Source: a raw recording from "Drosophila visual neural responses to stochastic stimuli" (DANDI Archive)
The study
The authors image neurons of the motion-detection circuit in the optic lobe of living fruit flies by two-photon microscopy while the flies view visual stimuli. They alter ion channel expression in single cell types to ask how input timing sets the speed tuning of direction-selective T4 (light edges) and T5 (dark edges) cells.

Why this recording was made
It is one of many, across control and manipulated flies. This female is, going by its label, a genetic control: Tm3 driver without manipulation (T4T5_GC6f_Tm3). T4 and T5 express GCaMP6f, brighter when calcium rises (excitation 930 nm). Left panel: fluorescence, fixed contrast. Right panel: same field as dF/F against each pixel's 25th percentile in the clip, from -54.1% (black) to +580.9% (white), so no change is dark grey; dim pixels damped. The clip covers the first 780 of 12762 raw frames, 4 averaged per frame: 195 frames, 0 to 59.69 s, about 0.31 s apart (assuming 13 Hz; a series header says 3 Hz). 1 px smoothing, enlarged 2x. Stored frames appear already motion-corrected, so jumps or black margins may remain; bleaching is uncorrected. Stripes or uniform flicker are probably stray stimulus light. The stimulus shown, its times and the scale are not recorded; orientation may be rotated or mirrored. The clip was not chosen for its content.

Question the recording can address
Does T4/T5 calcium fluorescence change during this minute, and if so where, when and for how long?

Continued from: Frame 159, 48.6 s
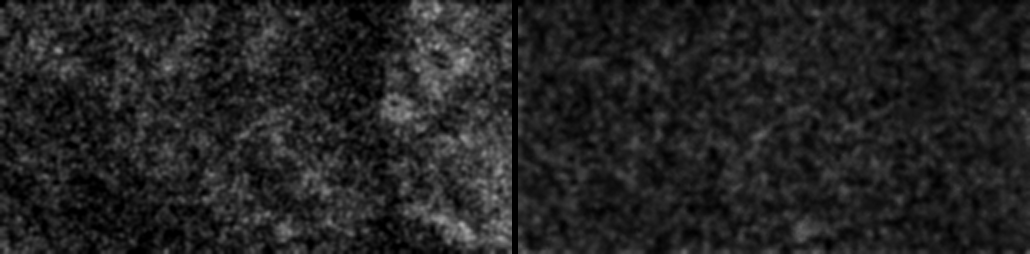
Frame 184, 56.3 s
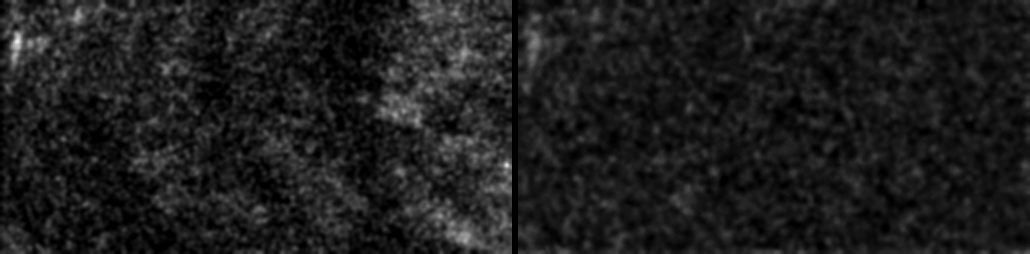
T4 and T5 neurites finished the fourth response and spent most of this interval at resting calcium, but a few processes are starting to respond again. The late activity at the field margin was near its resting level by about 50 s. At the margin farthest from the dense neuropil, a narrow neurite or terminal began to brighten at 56.0 s and now shows a modest dF/F rise, with fainter processes beside it. It was not visible at 55.1 s, and the dense neuropil's border clump has barely moved, so calcium entry is likelier than drift.

The background of stimulus light had returned to its starting level by about 51 s and began rising again only at about 55.7 s. A process in the same place brightened at 8.0 s, just after the first rise began, so these cells probably view a point that a new light edge reaches early.

A small branch in the faint region also rose modestly at 51.1 s and was gone by 52.3 s. It had been faintly visible at 49.8 s without a clear dF/F rise, so it is probably an indicator-rich process with a weak, isolated transient. The dense neuropil remains unresponsive.

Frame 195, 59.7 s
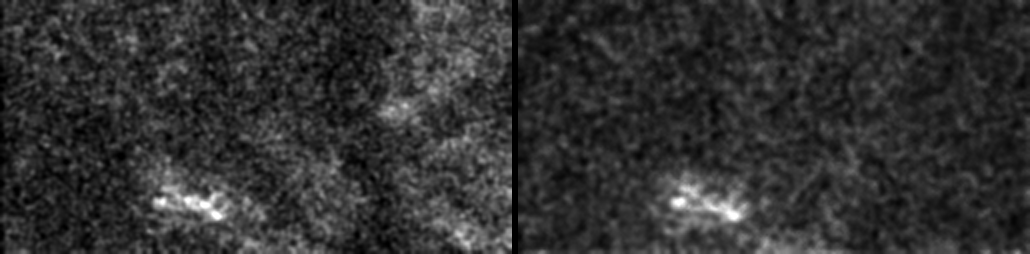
T4 and T5 neurites have begun a fifth strong calcium response as the clip ends. It entered at the field margin at 59.4 s, and by 59.7 s a branched group farther in, with two bright knots that are probably terminals or swellings, rose several-fold. Its position closely matches the group active at 11.7 s, and its inward advance follows the first sweep's direction. The two onsets lie 48 s apart and the stimulus light is rising in both, so T4 cells are probably responding to a repeat of the same light edge.

Weaker responses came first. The process at the far margin was raised from 56.0 s and faded by 57.8 s, while small processes along the adjoining margin brightened in turn until 58.5 s. A patch beside the dim gap rose modestly from 56.9 to 58.2 s. Similar places brightened weakly between 8.0 and 10.5 s, before the first sweep, so these are probably cells that view points the edge crosses earlier, rather than spontaneous activity.

This patch lies farther along the dim gap than those that accompanied the sweeps, so it is probably a different set of processes. The dense neuropil shows no clear rise here.

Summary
T4 and T5 cells compare the timing of inputs from neighbouring points in the eye. Known from other work, the preferred order of light-edge (T4) or dark-edge (T5) signals depolarises them, calcium enters and GCaMP6f brightens. Here their neurites mostly stayed at resting calcium, broken by five relays in the fainter, patchy region that entered at the field margin at about 11.4, 23.4, 32.6, 45.2 and 59.4 s; the last was cut off by the clip's end. Neighbouring groups rose in sequence, usually several-fold, each mostly for 0.3 to 0.9 s, and each full sweep lasted roughly 2 to 3 s. The first, second and fifth entered from one side along nearly the same sites; the third and fourth ran the opposite way along an adjacent set. A background of stimulus light, equal in the dim gap and the neuropils, rose around the first, third and fifth sweeps and fell around the second and fourth. Light and dark edges moving in two opposite directions, repeating after 48 s, probably drove them. Two other control flies show relays and light changes at nearly the same times, so spontaneous activity is very unlikely. Nothing here tests speed tuning or Tm3's role.

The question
Yes, T4/T5 calcium fluorescence changes, and the movie answers where, when and for how long. Strong responses lie in the fainter region: 11.4 to about 14.2 s, 23.4 to 25.5 s, 32.6 to about 35.7 s, 45.2 to 47.4 s with a weak tail to about 49.5 s, and from 59.4 s. The 12.6, 24.6, 34.5 and 59.7 s frames show active groups; 0.0 s shows rest. Weak responses occur at the far margin and beside the dim gap at 8.0 to 10.5 s and 56.0 to 58.5 s. The dense neuropil responds only weakly: its border clump at 12.6 s and a small patch at 33.2 to 34.2 s. The slow, uniform brightening and darkening is light, not calcium. The assignment of sweeps to T4 or T5 is inferred from that light, since the stimulus is not recorded.

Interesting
1. Light and dark edges seem to share a path, while opposite directions use adjacent paths nearer to or farther from the dense neuropil. This fits lobula plate layers, where T4 and T5 of one preferred direction end together and the neighbouring layer prefers the opposite direction (PMC8769539, PMC7069908). I am confident of the paths and directions, moderately of the layers. Test: show edges in four known directions and map each site's preference, labelling T4 and T5 separately.

2. The probable dark-edge sweeps looked weaker than the light-edge sweeps, most clearly the fourth against the third. T5 terminals may respond less, fewer may lie in this plane, or the bright screen may change the response. Confidence in the difference is moderate, as each edge was seen once or twice. Test: repeat each edge many times and compare single terminals.

3. Weak responses recur beside the main relays and before the first and fifth. They may belong to layers preferring other directions or to cells viewing points the edge reaches earlier. Their repetition at 48 s makes them likely real; their identity is open. Test: map their receptive fields and tuning, and add a structural marker to name the neuropils.

